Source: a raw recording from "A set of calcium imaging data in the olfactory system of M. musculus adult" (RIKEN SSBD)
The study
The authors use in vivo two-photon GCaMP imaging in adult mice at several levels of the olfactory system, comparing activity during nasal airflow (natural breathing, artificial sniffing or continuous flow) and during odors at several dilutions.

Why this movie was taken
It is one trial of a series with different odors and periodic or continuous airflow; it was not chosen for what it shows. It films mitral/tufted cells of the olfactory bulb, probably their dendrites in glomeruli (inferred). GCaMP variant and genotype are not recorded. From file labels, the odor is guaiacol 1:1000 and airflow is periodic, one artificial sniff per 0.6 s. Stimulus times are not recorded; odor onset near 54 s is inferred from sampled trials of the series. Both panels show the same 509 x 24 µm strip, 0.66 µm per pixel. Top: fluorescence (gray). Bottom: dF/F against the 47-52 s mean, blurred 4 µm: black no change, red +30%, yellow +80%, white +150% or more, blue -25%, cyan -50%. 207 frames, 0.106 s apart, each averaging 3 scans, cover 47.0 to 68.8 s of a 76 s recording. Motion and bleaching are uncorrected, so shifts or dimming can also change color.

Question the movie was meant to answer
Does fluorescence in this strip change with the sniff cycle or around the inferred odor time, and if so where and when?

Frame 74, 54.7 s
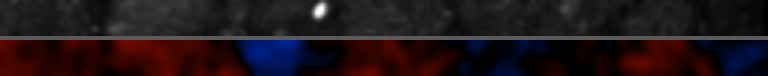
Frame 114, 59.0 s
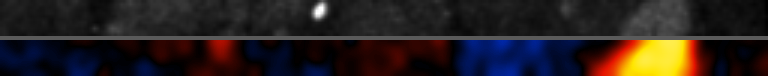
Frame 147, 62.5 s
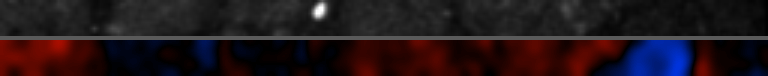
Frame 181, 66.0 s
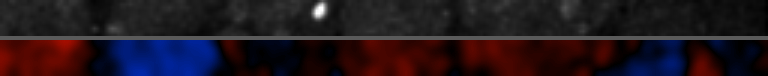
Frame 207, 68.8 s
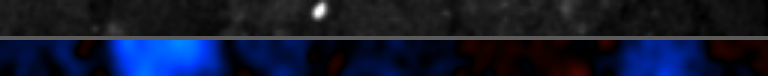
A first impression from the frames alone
A small element at the glomerular border stays raised for about 5 s after odor while the adjacent glomerulus is depressed. Seen: from 61.3 to 66.0 s nearly every sampled frame shows a small raised spot directly past the sharp outer edge of the far-end glomerulus, mainly in one half of the strip's width, while the glomerulus beside it goes to 16-22% below average. It stays raised at several sniff phases and is no longer distinct at about 66.3 s, near the time the glomerulus regains its rhythm. Earlier notes do not mention it. Its size and position suggest a juxtaglomerular soma (periglomerular, short-axon or external tufted cell). Inference: if it is an inhibitory interneuron, prolonged activity there would be a candidate source for the local depression. Alternatives are slow calcium clearance in a strongly driven tufted cell body, or a slight sideways shift of the border. During odor the spot is masked by the glare of the neighbouring glomerulus, so its onset is unknown.

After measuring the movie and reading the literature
A glomerulus-edge spot brightens after guaiacol ends
In all four guaiacol trials from one imaged strip of a mouse's smell center, a tiny spot at the edge of an odor-driven glomerulus was brightest in the roughly five seconds after the odor ended, while the glomerulus beside it was below its resting level.

The first reader saw a small raised spot beside a glomerulus after guaiacol. It is there: a faint structure, about 4-5 by 8 µm in this plane, visible even at rest in the dark gap past the glomerulus. After guaiacol it is 45-84% brighter than at rest in 4 of 4 trials, while the glomerulus is 45-51% below rest; in 2 of 2 acetophenone trials it is not raised. All six are one strip and one element, so nothing wider is claimed.

What is missing comes first. Odor duration was not varied, so an offset response cannot be told from a late-peaking onset response. Suppression during the odor, which would make this a rebound, is significant in only 1 of 4 trials, and glare from the glomerulus leaves errors of similar size at a spot-free height.

What is seen is a further rise when the odor ends. The raw spot goes up in 4 of 4 trials, by 1.3 to 3.2 units (p 0.029 to 0.057, at or near the floor of the test), although losing the neighbour's glare should have lowered it; in acetophenone it does not. It also climbs during the odor in 4 of 4, so slow build-up probably contributes. It declines from about 65.5 s, near baseline by 68 s in two trials, slower in trial 37.

Could processing produce it? Drift predicts 0.03 units against nearly 5, no frames repeat, and clipping is negligible. Averaging three scans and smoothing can mix in neighbouring light, but the glomerulus is darker than baseline when the spot is brightest. A baseline choice cannot explain it, since the unnormalised grey image shows it. One bright body shares part of the time course in three trials, but changes by 2% at most. Odor-locked axial movement is unlikely but untestable here.

Slow clearance is unlikely: the peak follows the odor, and the larger acetophenone response is gone within about 3 s. The reader's inhibitory source is unlikely: deeper depression after acetophenone occurs with no raised spot.

The element follows artificial sniffs at rest and loses the rhythm in continuous air, so it is neural. Its type, parent glomerulus and mechanism are untested. Offset and rebound responses of juxtaglomerular cells are published (PMC3578271). What I did not find in print is the contrast between two odors in one such element; the parent paper was not read. Next test: varied odor durations, with a full-field stack at this site.

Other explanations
1. Slow build-up excitation that merely peaks late: the raw trace climbs during odor in 4 of 4, and the fit climbs from early to +1.5 to +2.6 late in odor. The extra rise at offset argues against this alone, but it cannot be excluded without varied odor durations. ~25%.
2. Slow calcium clearance: against; the peak follows the odor, and the same spot after acetophenone falls from ~+18 (raw, includes glare) to ~+1 by 57-58.5 s, 2 of 2. ~6%.
3. Inhibitory interneuron causing the glomerular depression (reader): against; 2 of 2 acetophenone trials show deeper depression without a raised spot. Depression there could have another cause, so a contribution under guaiacol is not formally excluded. The population is inferred mitral/tufted. ~4%.
4. Shift, focus or display effect: in-plane shift excluded by size; odor-locked axial movement unlikely (odor-specific, controls inconsistent) but not directly testable in one plane. ~5%.

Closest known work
PMC3578271 (opened), nearest: in vivo two-photon imaging of juxtaglomerular cells; 3% of responders OFF, proven by varied odor durations, 12% INHIBITED, 4 of 7 recorded with rebound spiking; most odor-activated cells lie near a glomerulus of the same selectivity. Same: position and offset timing. Differs: organic dye; the passages read do not show a ~5-s rise beside a depressed glomerulus, nor one element responding at onset to one odor and after offset to another.
PMC6397952 (opened in part): mitral/tufted cells signalling concentration decrements; spikes, no glomerular position.
PMC6597857 (opened in part): diverse and suppressive inhalation-linked responses of superficial tufted cells; no offset rebound in the passages read.
PMC8059884 (opened in part): glutamate signals onto mitral/tufted cells with slow facilitating rises and increases outlasting odor; supports the build-up rival.
PMC11908152 (opened): no offset hits outside references.
PMC4585128, PMC6397951, PMC6175855: search results only.
Left as new: only this odor contrast and timing in one element.

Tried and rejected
Suppression at odor onset (claimed as likely in my first draft): not established after the template fit, significant in 1 of 4. Shift: rejected. General brightening: six control structures show no consistent change in the four guaiacol trials; printed output was cut before the acetophenone values. Chance hot spot: 99.4-99.8th percentile, but larger local changes exist elsewhere in every trial. Glare: three flank corrections and a template fit agree on the offset rise; the fit's control height shows up to 1.6 units residual in guaiacol and 2.0 in acetophenone. Clearance: rejected from acetophenone decay. Partner territory: none consistent; the x 110-180 territory was down after guaiacol in periodic trials but slightly up in continuous ones, so it cannot argue either way. Block-by-block spot and glomerulus after guaiacol: correlation -0.84, -0.69, -0.35, -0.68; after acetophenone +0.67, +0.66; slow trends in few blocks, no proof of coupling.

